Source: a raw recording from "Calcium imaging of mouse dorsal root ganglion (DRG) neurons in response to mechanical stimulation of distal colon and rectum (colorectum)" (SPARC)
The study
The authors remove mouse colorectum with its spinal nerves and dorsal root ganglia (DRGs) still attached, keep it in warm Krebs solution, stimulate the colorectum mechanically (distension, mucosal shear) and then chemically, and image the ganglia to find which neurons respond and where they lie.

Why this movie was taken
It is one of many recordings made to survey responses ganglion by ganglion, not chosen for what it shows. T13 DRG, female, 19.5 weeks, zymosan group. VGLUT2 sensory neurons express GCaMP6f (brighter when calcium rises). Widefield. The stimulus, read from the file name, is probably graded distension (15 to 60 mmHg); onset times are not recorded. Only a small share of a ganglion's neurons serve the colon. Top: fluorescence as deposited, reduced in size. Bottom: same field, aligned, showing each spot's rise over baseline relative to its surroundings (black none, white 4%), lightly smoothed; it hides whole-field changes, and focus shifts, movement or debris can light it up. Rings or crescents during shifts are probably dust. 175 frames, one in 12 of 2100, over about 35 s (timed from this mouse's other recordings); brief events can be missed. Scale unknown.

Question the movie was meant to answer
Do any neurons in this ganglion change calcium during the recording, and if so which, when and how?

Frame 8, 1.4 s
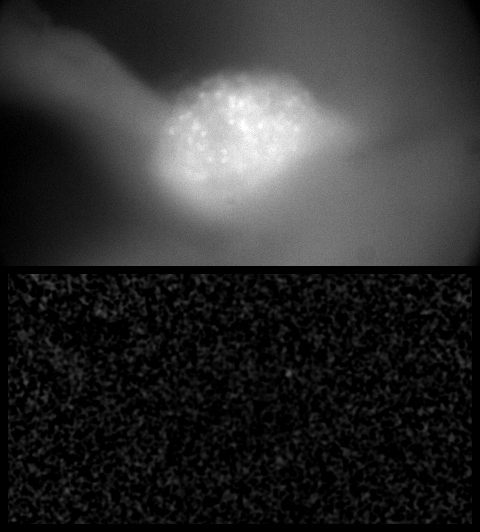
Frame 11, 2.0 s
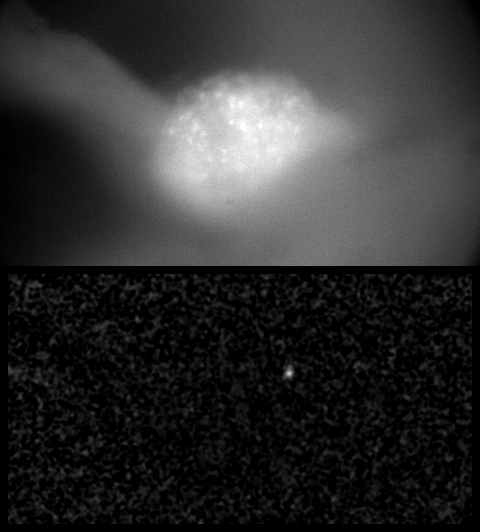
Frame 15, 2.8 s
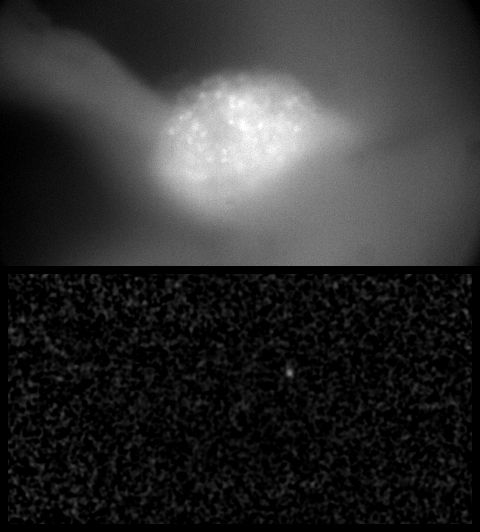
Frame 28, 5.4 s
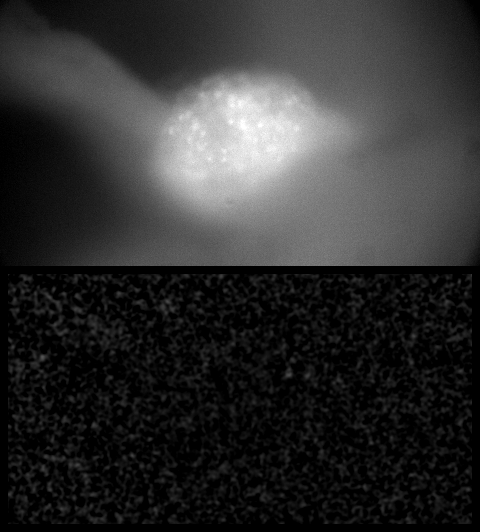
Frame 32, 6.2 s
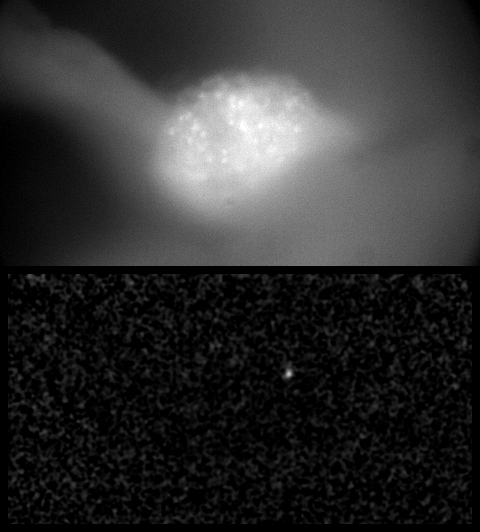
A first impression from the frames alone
The first neuron's loads may recur about every 3.7 to 4 s and then stop. In the frames and notes, this soma's calcium crests at about 1.8 s, climbs steeply at about 6 s, and crests again near 9.9, 13.6, 17.5 and 21 s. The last three crests are progressively weaker, and none is seen at about 25 s. The notes call this irregular, but from 6 s on the spacing is nearly even. Inference: a slow rhythm may drive the cell, such as phasic contraction of the colon wall, bursting in the afferent itself, or a periodic disturbance from the perfusion. A rhythm would explain firing before any likely pressure step and the single burst near 17.5 s. Caveats: there are only about six cycles, the pattern was picked after the fact, the 5.0 s transient is off beat, and calcium stayed up between 6 and 10 s.

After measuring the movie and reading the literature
Neuron's bursts are real, steady rhythm unproven
One nerve cell in a ganglion wired to the gut lights up repeatedly for about 20 seconds and then goes quiet, but in this single short recording its bursts cannot be told apart from irregular ones.

The tests that would settle this (the full 2100-frame trace, gut pressure or wall motion, a repeat run with many bursts) cannot be run here. What follows concerns one cell in one recording.

The cell is truly active. A compact soma brightens by about 3% in the processed panel and 6% in the raw fluorescence, in place and without matching movement; its last clear transient is at 21.1 s. The raw panel agrees, so the projection did not create the bursts, though it smooths and clips them.

Whether they keep time is doubtful. There are about 11 crests, and onset intervals run from 0.6 to 4.0 s. The reader's series skips several, including 14.5 s, higher than the listed 13.6 s. In favour of a rhythm, the spectrum does peak near 3.8 s, the band chosen afterwards holds 59-65% of the power (p 0.001-0.013), and a coarse threshold gives intervals of 3.0-4.6 s. Against it, the peak at any period has p 0.04-0.06 with one detrend and 0.19-0.26 with two others, the period moves from 3.65 to 7.9 s with the segment, and autocorrelation is 0.09-0.19 (p 0.19-0.53) where well-timed simulations give 0.63-0.74. Simulations with 0.8 s jitter are missed too, so a loose rhythm is not excluded.

Does the stimulus explain the bursts? Distension tugs the ganglia. One L2 movie shows four 5-s steps clearly, and the main movie has edges that match the last two; the paper describes such steps. The shear run also passes the fit's null test, so the fit alone is not specific, and the first onset here is uncertain between 5.2 and 6.8 s. On this clock the signal averages 2.70, 2.06, 0.32 and 0.02% in the four windows. The third still holds the 21.1 s transient; only the fourth is silent. Locking to the steps is not shown (p=0.18), and the first gap is as active as the second step. The 1.8 s burst precedes any detected displacement; the 5.0 s one may not precede the first step. The ascending order of pressures is inferred.

No mechanism was tested. Wall contraction is weak: mouse colon rings contract 0.43 times a minute, not 16, and ganglion motion hardly follows the cell. A common perfusion beat is unlikely because cell 2 starts eight seconds later, though a weak correlation of 0.37 remains. None of 5 other movies shows the rhythm, but only 2 contain this ganglion, with at most one event.

The nearest paper, PMC7991386, uses the same preparation and reports no such rhythm in the passages read; spontaneous DRG transients are known from PMC11017743. Nothing new remains beyond one irregularly bursting neuron.

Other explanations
(1) Response to the two lowest pressure steps plus a spontaneous burst, then adaptation. For: high signal in windows 1-2, trough at 12.1 s in the first gap. Against: circular-shift p=0.18, gap 1 as active as step 2, rises at 6.0 and 12.2 s lead the fitted onsets; the first onset is uncertain by 1.6 s. Can coexist with the best explanation; 0.3 as the main cause of the 6-18 s activity.

(2) A 3.7-4 s drive from gut-wall contraction. For: the spectral peak at 3.8 s; nifedipine is in the bath of the group's 2019 paper but did not show in the 2021 Krebs recipe, so contraction is possible. Against: low autocorrelation; mouse colon rings contract at 0.43/min, or 2.6-5/min in the TTX set, not 16/min; ganglion motion has its main period at 7.8-7.9 s and correlates 0.09-0.19 with the cell. Small fast ripples and gut-wall motion were not measured. 0.1.

(3) Intrinsic rhythmic bursting. For: a burst at 1.8 s. Against: irregular onsets; silent under shear. 0.1.

(4) Perfusion or illumination periodicity. Against: cell 2 starts at 9.4 s with its own times; correlation with cell 1 is 0.37, broad, at lag 0, which leaves a weak shared influence open. 0.05.

(5) Focus or movement artefact. Against: compact fixed blob in raw and processed panels. For: the 5.0 s event lies next to a motion jump at 5.2-5.6 s. 0.05.

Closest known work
Nearest: PMC7991386 (opened, passages): same preparation, reporter and stimuli; classifies cells by step response; no burst rhythm found. Nothing is left as new beyond one irregularly bursting cell. 
PMC6513768 (opened, passages): same group, lumbosacral ganglia; transients return to baseline in 1-2 s and sum above 0.5 Hz, which can explain the sustained 6-10 s signal. 
PMC11017743 (opened, passages): spontaneous calcium transients in mouse DRG in inflammatory pain, silenced by lidocaine on the nerve; same kind of event, but lumbar ganglion in vivo, no colon stimulus. 
PMC6288476 (opened, passages): review; muscular afferents respond to contraction, so the contraction idea is possible. 
PMC5739434 (opened, passages): rat bladder afferents fire with spontaneous pressure waves (about 8.5/min); other organ, pressure recorded. 
PMC5475348 (opened, passages): mouse colon rings contract at 0.43/min. 
PMC3791392 (opened, passages): stretch-activated firing of mouse colon endings with muscle paralysed.

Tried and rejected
Panel-only artefact: rejected; the raw, unsmoothed top panel gives the same main crests. The panel's clipping at zero and time smoothing hide dips and single spikes; one frame in 12 is kept (0.2 s), which cannot alias spikes into a 3.8 s beat unless firing is locked to the sampling, and this was not testable. Movement as the source of the main bursts: rejected. Rhythm by autocorrelation: not significant. Rhythm by spectrum: borderline with one detrend only, plus a post-hoc band test in its favour. Positive controls: detected at 0-0.2 s jitter, mostly at 0.4 s, not at 0.8 s. Shared drive with cell 2: weak. Stimulus clock: four-box fit exceeds 40 phase-randomised nulls (p<0.025), but the shear run, which should have no four pressure steps, also passes (partial R2 0.33), so the test is not specific; the clock rests on the matching edges and the L2 movie. Step locking of cell 1: p=0.18, not shown. Not possible here: full-rate trace, gut pressure or wall motion, relaxant.

